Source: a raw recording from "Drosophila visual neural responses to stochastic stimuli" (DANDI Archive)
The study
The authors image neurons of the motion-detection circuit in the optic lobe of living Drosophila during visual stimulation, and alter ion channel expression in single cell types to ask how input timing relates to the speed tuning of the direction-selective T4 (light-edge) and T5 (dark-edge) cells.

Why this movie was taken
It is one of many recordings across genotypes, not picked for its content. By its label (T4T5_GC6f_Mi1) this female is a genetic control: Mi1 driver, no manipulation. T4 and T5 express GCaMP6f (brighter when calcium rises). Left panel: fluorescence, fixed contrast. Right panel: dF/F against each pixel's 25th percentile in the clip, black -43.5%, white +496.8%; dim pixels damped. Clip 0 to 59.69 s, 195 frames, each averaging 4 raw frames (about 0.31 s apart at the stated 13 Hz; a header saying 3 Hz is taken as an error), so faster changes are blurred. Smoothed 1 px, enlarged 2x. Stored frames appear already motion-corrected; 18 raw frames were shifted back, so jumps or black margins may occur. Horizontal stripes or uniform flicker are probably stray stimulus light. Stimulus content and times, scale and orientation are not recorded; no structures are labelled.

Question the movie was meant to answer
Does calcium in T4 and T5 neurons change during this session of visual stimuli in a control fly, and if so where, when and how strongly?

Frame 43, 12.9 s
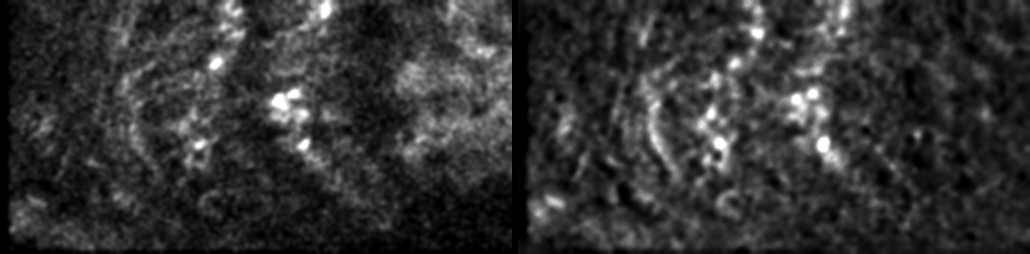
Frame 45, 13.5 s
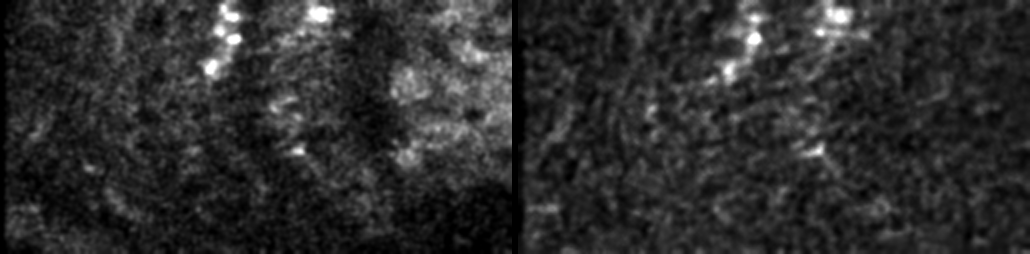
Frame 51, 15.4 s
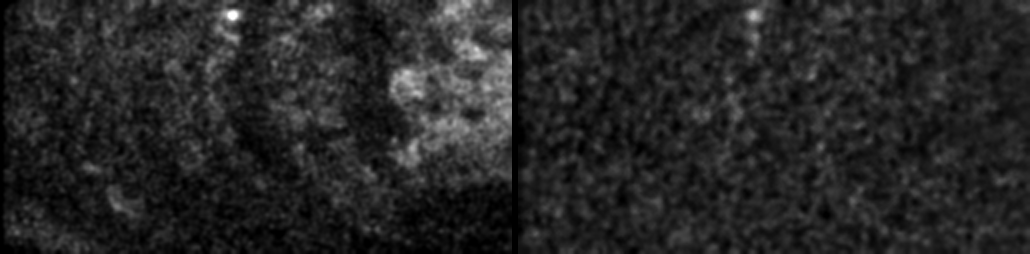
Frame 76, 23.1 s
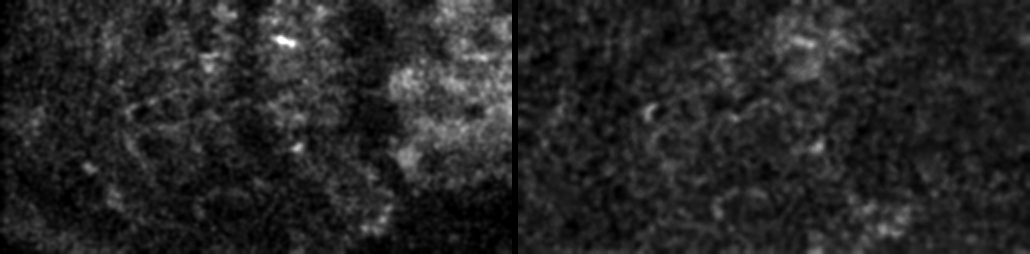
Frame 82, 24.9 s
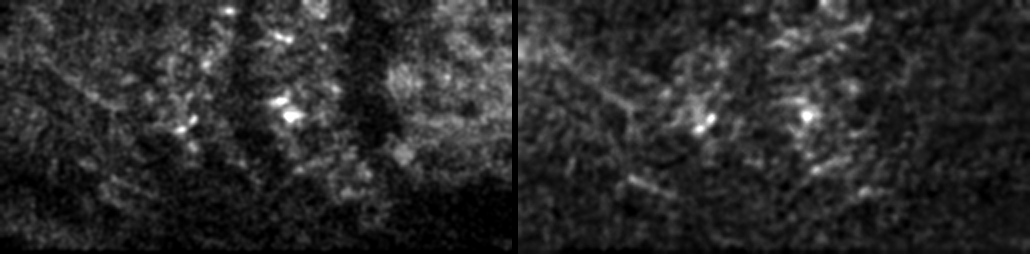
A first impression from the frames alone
The same boutons appear to fire in sweeps of opposite direction but the same light polarity. Seen: the bouton chain at 12.9-13.5 s and the one at 33.5-34.2 s have almost the same spacing and position, and the nearer band's field-edge site also recurs. The first sweep ran toward the field edge and the second away from it. Stray light rose in both, so T4 is the likely common cell type. Established: a T4 terminal should strongly prefer one direction. Inference: either terminals of opposite preference overlap below the resolution, the two edges share a motion component these cells prefer, or some terminals are weakly direction selective in this fly. The notes mention shared boutons only in passing; the match looks close to bouton-for-bouton.

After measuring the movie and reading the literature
Same nerve endings fire in opposite light sweeps
In one control fly, five neighbouring spots in the motion-detecting circuit lit up in the same places and about as strongly when a wave of activity, probably driven by a bright edge, crossed the field one way and then, 22 seconds later, the reverse way, while five comparison spots in the same view responded mainly to one of the two sweeps.

T4 and T5 terminals in the fly's lobula plate each favour one direction of motion, and in this recording waves of calcium cross the map, probably as edges pass. The reader noticed a chain of boutons at the field edge lit by two waves travelling opposite ways. In this one fly, with one light sweep each way, the pixels bear that out. After registration, 5 of 5 chain sites recur with centroids 0.19-0.63 px apart; 2 of 3 near-band edge sites do so below a pixel. Peak maps correlate at 0.93, though a quiet-period map already gives 0.64. Two sweeps run toward the field edge and two away, with background light rising and falling in turn, and timing mirrors in 36 of 38 row bands.

Bouton centres are clipped by the display, so equality was judged on unclipped flanks: 1-min/max is 0.00-0.21 in 5 of 5 chain sites, against 0.68-0.93 in 5 of 5 comparison sites picked as one-sided. Response area is less balanced (index down to -0.23), and some flanks respond nearly as much to dark sweeps, which weakens the T4 label.

No cause was tested: the stimulus log, repeats at the chain, unclipped data, other depths and subtype labels are missing. The best reading is ordinary: the cells prefer a direction across the sweep axis, as known for vertical and diagonal subtypes (PMC8769539), against average selectivity near 0.8 (PMC5582866). Against it, the chain lies in the far band, whose lower part holds one-direction sites, and its responses are large. Overlapping opponent terminals, orthogonal edges sharing a component, and an edge-appearance response all remain open; the 48 s cycle mildly favours a reversing pair.

Could the processing have made it? Averaging four raw frames and smoothing blur time and merge close boutons, so they cannot separate one cell from two overlapping ones; a single plane has the same limit. They would not create one-direction sites beside shared ones. Clipping did inflate the apparent equality. The one-minute excerpt leaves one presentation per direction, because the partial L1 repeat stops short of the chain.

The sharing appeared in 0 of 4 other flies: balanced strong pixels were 48% here (27% unclipped) and 0-5% there, with registration poor in some. Sweep reversal was visible in 4 of 4 but fitted in only 3. The source paper could not be opened. The observation is real within this clip; weakly selective T4 terminals are not shown.

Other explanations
1. Edges not truly opposite but sharing a component these cells prefer (orthogonal edges seen along an oblique map axis): about 17%. For: explains equal strength simply. Against: an apparent 48 s cycle with only two light sweeps fits a back-and-forth pair better (inference); mirrored timing agrees but does not exclude this.
2. Two opponent terminals overlapping below resolution: about 17%. For: an extra axon line is lit in L1; one plane only. Against: five sites would have to coincide within 0.63 px at similar strength, while one-direction sites lower in the band are separate.
3. Response to edge appearance, screen border or flicker rather than motion: about 10%. For: the chain fires first as L2 begins; separate early-onset sites exist (L1on/L3on r 0.77). Against: chain peaks run from frame 107 to 110 by position (clipped values), and mid-field near-band sites also share.
4. Non-T4 cells labelled, or unusual calcium or health in this fly: about 8%. A neighbouring site (10,113) is active without any sweep, and 4 of 4 other flies lack the sharing. Not excluded.
5. Motion, focus, averaging or display artefact: about 3%. Registration and one-direction sites argue against a location artefact; clipping inflates equality at centres and was avoided with flank pixels. Focus change in depth was not measured.

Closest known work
NEAREST: PMC8769539 (opened by passages): T4/T5 terminals in the lobula plate, GCaMP6f, ON/OFF edges in eight directions; layers C and D tuned up or down, A and B with diagonal subtypes and a broad noise class. Off-axis cells in one plane are therefore known. Left as possibly new: a cluster in the far band answering both opposite light sweeps about equally beside one-direction sites; not described in the passages read.
PMC5582866 (opened by passages): T4/T5 direction selectivity about 0.8 on average for gratings and edges; our one-direction sites resemble this, the chain does not.
PMC5047565 (opened by passages): lobula plate regions shared by diagonal and cardinal grating motion; regions not boutons, and not opposite directions.
PMC13211874 (opened by passages): blocking C2/C3 raises T4 responses to non-preferred motion; a manipulation, while this fly is a control.

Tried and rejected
Equal peak dF/F at bouton centres first looked like striking evidence; a saturation check showed clipping, so flank pixels were used. The idea that frames 186-195 were a third direction sparing the shared sites was rejected: that window matches L1 at a 156-frame lag and covers too little of the sweep. A different axon for each sweep was suggested by the overlay, but the L2 line is also lit in L1; this does not show it is one cell. Shape correlation on less-clipped frames reached only 0.61. A plane fit of sweep direction failed to show reversal in 3382.

